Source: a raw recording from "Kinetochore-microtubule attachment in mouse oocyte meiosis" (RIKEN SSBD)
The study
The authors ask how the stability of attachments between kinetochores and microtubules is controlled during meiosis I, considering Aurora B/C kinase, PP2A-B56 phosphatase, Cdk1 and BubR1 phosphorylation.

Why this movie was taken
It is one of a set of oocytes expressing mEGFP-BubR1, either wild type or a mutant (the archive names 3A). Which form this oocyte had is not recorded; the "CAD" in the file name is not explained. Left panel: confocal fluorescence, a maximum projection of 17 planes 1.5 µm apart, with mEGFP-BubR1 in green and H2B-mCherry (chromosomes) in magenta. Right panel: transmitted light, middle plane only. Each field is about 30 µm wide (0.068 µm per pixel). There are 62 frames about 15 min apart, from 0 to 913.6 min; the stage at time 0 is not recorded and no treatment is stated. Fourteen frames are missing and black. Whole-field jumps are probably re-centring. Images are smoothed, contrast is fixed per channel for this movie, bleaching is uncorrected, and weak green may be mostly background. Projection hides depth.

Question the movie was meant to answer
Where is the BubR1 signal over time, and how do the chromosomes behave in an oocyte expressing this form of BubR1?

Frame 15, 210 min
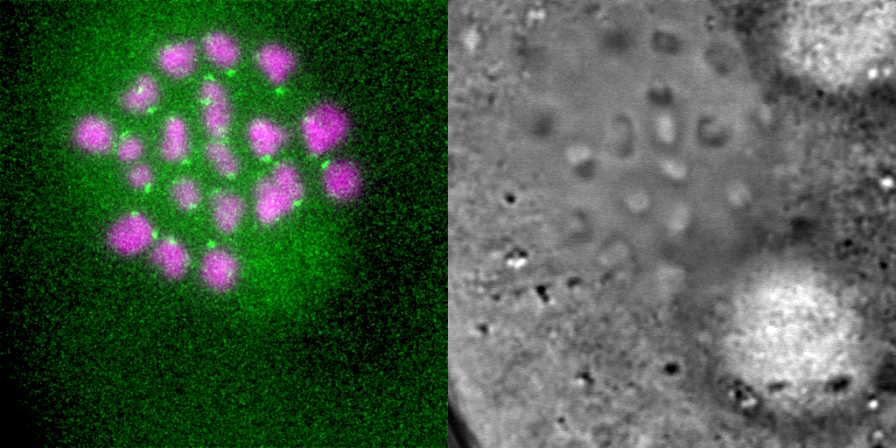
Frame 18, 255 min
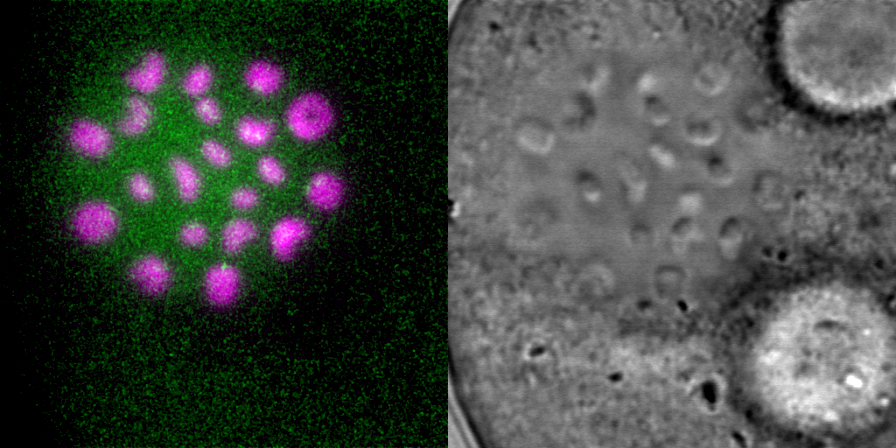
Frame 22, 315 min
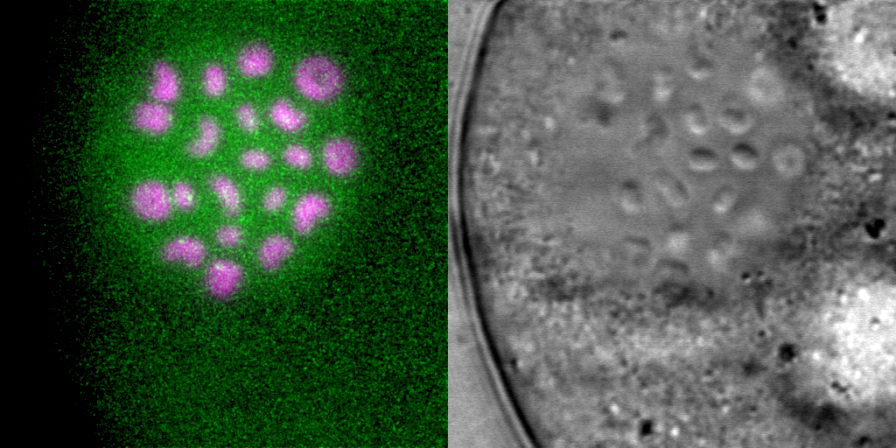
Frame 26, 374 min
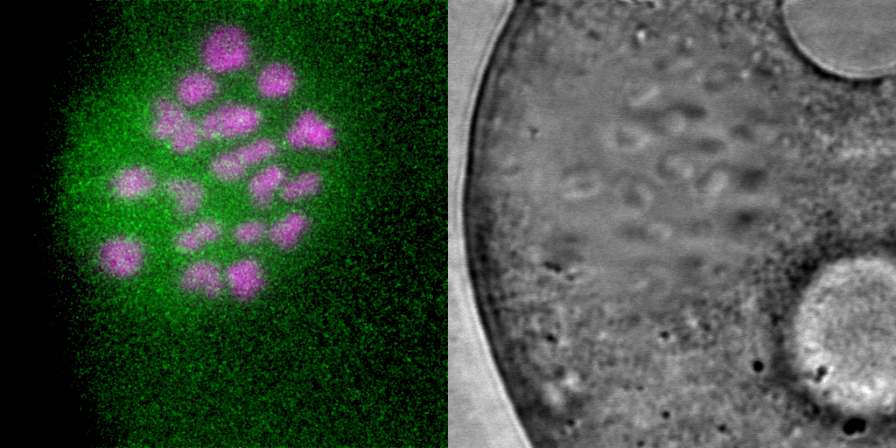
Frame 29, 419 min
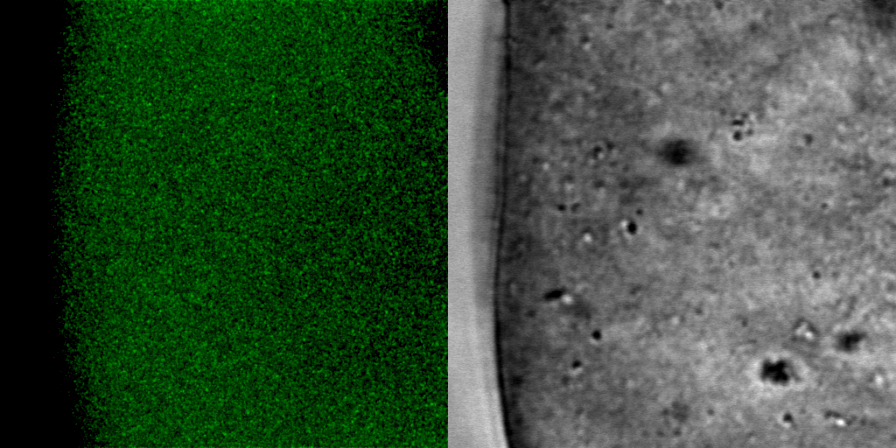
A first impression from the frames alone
BubR1 foci drop sharply within about 30 min, more than two hours before anaphase I. About 30 BubR1 foci are distinct at 225 min, about a dozen weak ones at 255 min and almost none at 329-389 min. H2B still shows about 20 unsegregated bivalents at 389 min. The main drop is fast compared with the 3 h or so in which foci persisted, and the rosette keeps its neighbours across it, so alignment did not visibly change when BubR1 left. Known: kinetochores shed BubR1 as they gain microtubules. Inference: attachment matures, or BubR1 recruitment is shut off, as a near-synchronous step well separated from anaphase. Diffuse BubR1 dips at 255 min too, but it recovers by 315 min while bright foci do not, so the dip cannot fully explain the loss.

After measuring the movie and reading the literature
BubR1 fades over about 90 minutes before anaphase
In this egg cell the checkpoint protein BubR1 fades from the chromosomes' attachment sites more than two hours before they separate, but over about 60 to 120 minutes rather than 30, while the spindle is also turning to face the camera, which may make the fall look steeper.

Two limits come first. The movie is a maximum projection without a kinetochore marker, so BubR1 per kinetochore could not be measured, and five frames around the event are missing. The cause of the loss is therefore untested.

Kinetochores of mouse oocytes load checkpoint proteins after the nuclear envelope breaks down and shed them as meiosis I proceeds. The first reader saw BubR1 foci drop within about 30 min, more than two hours before anaphase I.

The loss is there. With a noise limit calibrated on non-chromatin areas, L18 has 38 foci at 150 min, 27 at 225 min, 13 at 255-270 min and 2 at 389 min, when bivalents are still unseparated. Foci return in meiosis II, so bleaching does not explain it. Real foci added to later frames are found about as often as in earlier ones, so haze alone does not explain it; depth was not modelled.

The 30 min duration is not supported. Foci dim from about 165-180 min. A sigmoid of 60-120 min, centred near 235 min, fits better than one of 30 min. In the first reader's favour, the largest change between readable frames is at 225-255 min, and 16 of 18 matched bivalents fall there. But that frame is dim across the green channel, and the spindle is turning end-on, with its haze axis ratio rising from 0.75 to 0.94.

Projection can produce such a drop. In L11, foci fall from 20 to 6 in one frame as the spindle tips and return to 20-21, and across 19 frames fewer are detected when more lie over chromatin (rho -0.56). L9 shows no such correlation, and its own dip coincides with a background change. So turning is a likely contributor in L18, not a proven one. L18's haze is still round at 374-389 min, so its lack of recovery is weak evidence.

The loss before anaphase is seen in 3 of 3 movies with a visible anaphase (L18, L19, L9). L9 is the cleanest, fading over about three hours while side-on; L19 fades although it ends more side-on. A 30 min step is the best fit in none of the three.

This is expected. Live Mad1 in mouse oocytes declines continually from 3 to 7 h after envelope breakdown (PMC5665484). Bub3 leaves kinetochores by aligned metaphase I and returns at metaphase II (PMC2765619). The source paper could not be opened, so whether it plots this decline is unknown. What is left as new is at most the BubR1 time course.

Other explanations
1. Near-synchronous switch-off in about 30 min (about 10%).
- For: largest change between readable frames is at 225-255 min; 16 of 18 matched bivalents fall.
- Against: prior decline from about 165-180 min; 30 min fits worse in L18, and worse still in L9; the frame is dim and the spindle is turning. Synchrony between kinetochores was not measured, because superposed kinetochores cannot be separated.

2. Mostly optical loss from the end-on view and depth (about 12%).
- For: L11's reversible drop; L18 may not be clearly side-on again before anaphase.
- Against: side-on loss in L9 and loss in L19; haze injection test. That test does not model depth, and in its strict 'maximum' mode recovery is low everywhere: 0.19-0.28 in frame 16, 0.10-0.31 in frames 19 and 22.

3. Bleaching (under 3%). Foci return in meiosis II.

4. BubR1 form (wild type or 3A). Cannot be tested; unlabelled.

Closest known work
Nearest: PMC5665484 (opened). Live Mad1-GFP with H2B-mCherry in mouse oocytes. Kinetochore Mad1 is maximal up to 3 h after envelope breakdown, then declines continually from 3 to 7 h until anaphase. Same system and similar timing; the protein is Mad1, not BubR1.

- PMC2765619 (opened). Bub3, BubR1's partner, is clear at mouse kinetochores in late prometaphase I, undetectable at aligned metaphase I and back at metaphase II. Fixed material, Bub3.
- PMC5347135 (opened). BUBR1 at human oocyte kinetochores decreases and rapidly disappears at anaphase onset. Same protein; human, fixed, later timing.
- PMC12214816 (opened). Same laboratory. NDC80-pT567 is high in prometaphase and falls in metaphase; BUBR1-3A reduces kinetochore PP2A-B56 and raises the mark. Different readout.
- PMC7072534 (opened). Review; summarises Yoshida 2015 as timed, tension-independent accumulation of phosphorylated BubR1 and PP2A-B56.
- PMC4439927. Tried; not in the open collection.

Left as new: only the live BubR1 time course in a few oocytes, which the unread source paper may already show.

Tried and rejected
- Fixed-threshold and negative-peak counts: too noise-limited; replaced by the calibrated limit.
- Haze alone as the cause: rejected by adding real foci to later frames, with depth not modelled.
- My first estimate of 'roughly two hours' for L18: replaced by 60-120 min after fitting.
- L9's dip as a clean example of turning: withdrawn, because background changes at the same frame and the correlation is zero.
- L18 at 374-389 min as a clean side-on control: weakened, because its haze stays round.
- Bleaching: rejected by return in meiosis II.
- Wild type against 3A: not possible, labels absent.

